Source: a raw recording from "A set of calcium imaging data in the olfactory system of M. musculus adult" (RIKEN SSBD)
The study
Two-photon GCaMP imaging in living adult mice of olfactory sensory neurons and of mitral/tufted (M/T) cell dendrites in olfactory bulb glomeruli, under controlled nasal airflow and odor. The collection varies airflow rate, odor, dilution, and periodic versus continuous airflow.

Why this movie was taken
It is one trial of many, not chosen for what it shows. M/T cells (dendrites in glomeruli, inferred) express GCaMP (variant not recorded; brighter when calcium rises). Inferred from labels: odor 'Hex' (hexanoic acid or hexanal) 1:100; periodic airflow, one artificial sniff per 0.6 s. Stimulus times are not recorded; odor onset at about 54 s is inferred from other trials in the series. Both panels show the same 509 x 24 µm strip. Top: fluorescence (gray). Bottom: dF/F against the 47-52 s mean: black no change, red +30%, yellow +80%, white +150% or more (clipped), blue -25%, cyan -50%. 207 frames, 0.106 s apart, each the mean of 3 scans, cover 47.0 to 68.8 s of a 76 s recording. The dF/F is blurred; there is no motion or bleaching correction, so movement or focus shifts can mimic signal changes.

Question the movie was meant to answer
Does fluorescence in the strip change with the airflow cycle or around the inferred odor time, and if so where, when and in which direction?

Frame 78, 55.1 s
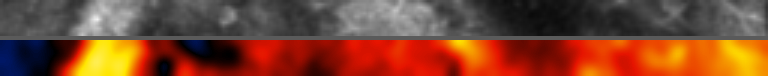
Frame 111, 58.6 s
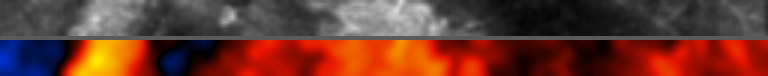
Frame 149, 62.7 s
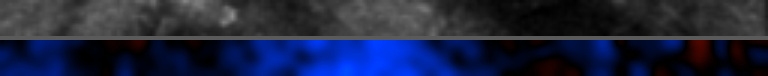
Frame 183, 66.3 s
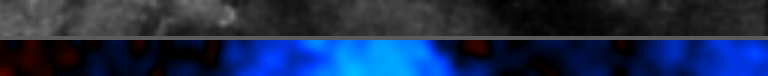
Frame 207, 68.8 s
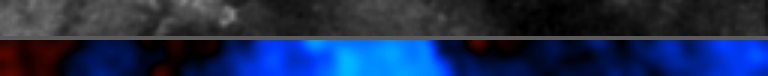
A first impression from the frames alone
Post-odor undershoot depth does not follow odor response size, and instead resembles the strength of the clean-air rhythm. Seen: the second territory gives the largest initial odor response (about +130%), yet dips only about 10-15% afterward and is near or slightly above its mean by 67.5 s. The central glomerulus responds less at first (about +95%) but sinks to about -40% and stays there; tissue beyond the gap (+120%) settles at about -20 to -25%. Before odor, the central tufts had the strongest airflow rhythm and the second territory a weak one. Inference: the undershoot may be loss of ongoing airflow-driven calcium rather than fatigue or bleaching in proportion to odor activation. The central and beyond-gap responses also lasted longer, so total response rather than peak must be compared. Only three regions are available.

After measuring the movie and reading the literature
After odor, a strongly air-pulsed glomerulus goes quiet
After an odor ended, the parts of one mouse olfactory bulb strip that had pulsed most with clean air sank furthest below their starting brightness and almost stopped pulsing, while a neighboring glomerulus with a higher peak but smaller total odor response barely sank and kept about half its pulse.

This rests on one strip, one odor and two trials, with about four or five distinct units; no no-odor trial or manipulation was available, so cause is untested.

Clean-air pulses drove calcium every 0.6 s, strongly in the central glomerulus, left flank and right edge (25-31% of mean), weakly in the second territory (14%). Odor excited the second territory to a higher initial peak than the central glomerulus, though its total response was smaller (4.6 against 6.0). Afterwards the second territory settled 10% below baseline, central 54%, right edge 43%. The dF/F panel gives -7, -36 and -22%, near the first reader's numbers.

The first half of the claim needs narrowing. Dip depth is poorly related to odor peak: rho -0.2 over 18 odor-responding blocks in the periodic trial, but 0.41 in the continuous one. Total odor response is different: over 25 blocks it gives 0.84, against 0.96 for rhythm, and it equals or beats rhythm when the central area or the right-hand tissue is omitted (0.95 against 0.86; 0.96 against 0.94). Rhythm's advantage therefore comes from contrasting those two areas. In absolute units the two predictors tie. Blocks also share glomeruli and mix active with static light.

The fate of the rhythm is more informative. It fell by 89-96% in the three most strongly pulsed regions (3 of 9), by 70-76% in two, and by about half in the second territory and soma, while the left edge and mid strip still oscillated. The pulses were therefore probably still arriving. That supports regional loss of ongoing activity.

The continuous-airflow trial shows no detectable rhythm yet dips with a similar map (rho 0.94). In 4 of 4 deep-dip regions its floor is within 8% of the periodic floor, despite lower baselines. So the dip cannot simply be the missing sniff-locked wave; basal calcium, pulsed or steady, is lost. Three of 3 regions tested recovered 34-38% there, against 0-2% in the periodic trial before the film ends. Bleaching and movement are unlikely, although central fine structure changed as it dimmed.

I favor loss of ongoing activity (about 60%), perhaps triggered by sustained odor activation; adaptation scaled to total response remains a serious rival (about 30%). The second territory dips less than its rhythm predicts, so the rule is imperfect.

Airflow-driven basal activity is known (PMC13116878), as is suppression through reduced drive (PMC8059884). The remaining lead is that post-odor silence is regional and tracks clean-air activity. The likely source paper could not be read and may show it.

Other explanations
1. Dip follows total odor activation (adaptation, fatigue), about 30% as the main rule: integral rho 0.84, and 0.92-0.96 with central or right omitted. Against: right edge has a larger integral (8.15) than central (5.98) yet a smaller dip in both trials; partial after rhythm 0.39 and -0.17. Compatible with the best reading as its trigger.
2. One active source mixed with static background: likely contributes to the high block correlation within the central area, where all three measures covary (rhythm 0.95, integral 0.92 over 10 blocks). It does not explain B (dip/odor peak 0.04 against 0.16-0.35 in six other dipping regions) or the lost rhythm.
3. Bleaching, under 3%: no link to brightness; partial recovery in the continuous trial. Pre-odor drift was -0.9%/s central and -1.7%/s right edge in the periodic trial, in the direction of bleaching, but too slow alone for the fast fall and absent at the right edge of the continuous trial.
4. Movement or focus, about 5%: shift at most 0.1 px, left structure r=0.984; central structure fell to 0.77 as it dimmed, so a purely local axial change is not strictly excluded.
5. Airflow stopped after odor, under 5%: 0.6 s rhythm persists in several regions.
6. Peripheral adaptation versus lasting inhibition: not distinguished.

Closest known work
Nearest opened: PMC13116878 (passages): glomerulus-specific basal activity, partly driven by nasal airflow, which permits graded decreases. Same: ongoing airflow-driven activity differs between glomeruli. Left as new: its near-total loss for seconds after odor in some regions of one strip, with depth tracking clean-air rhythm.
PMC8059884 (passages): M/T suppression usually accompanies reduced glutamate input; adaptation or reduced ongoing drive proposed. Differs: suppression scored to 0.5 s after odor offset; no comparison with clean-air rhythm in passages read.
PMC3610170 (passages): sniff-locked M/T signals and habituation; no link to a post-odor dip seen.
PMC11908152 (passages): suppression of M/T glomeruli grows with excitation across concentrations.
PMC5179112 (passages): respiration-locked inhibition gates M/T responses.
PMC4672005 (passages): M/T adaptation; cites an odor-afterimage paper, PMC3761593, which could not be opened.
PMC8275716 (passages): odor-evoked calcium decreases. PMC5719977 (opened, no matching passage). PMC8474650 (not opened; abstract opening): adaptation of odor responses in the bulb.

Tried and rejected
Rejected as explanations: lateral movement, bleaching, baseline brightness, airflow stopping, detector offset, shared baseline frames. Rejected as a claim: that rhythm is a robustly better predictor than integrated odor response.
Could processing or excerpting produce it? The dF/F scale changes the size but not the order of the three named regions. Three-scan averages at 0.106 s resolve a 0.6 s rhythm. Clipping affects 4% (periodic) and 10% (continuous) of central pixels at peak, so central peak is slightly understated. The film stops at 68.8 of 76 s, so recovery in the periodic trial is unknown. Blur and column averaging mix neighbors and inflate block correlations.
A first motion script failed and was rerun. Side observation: at 61-63 s of the periodic trial, central beats are about 180 degrees from the clean-air beats, while B and left edge keep phase; not pursued.

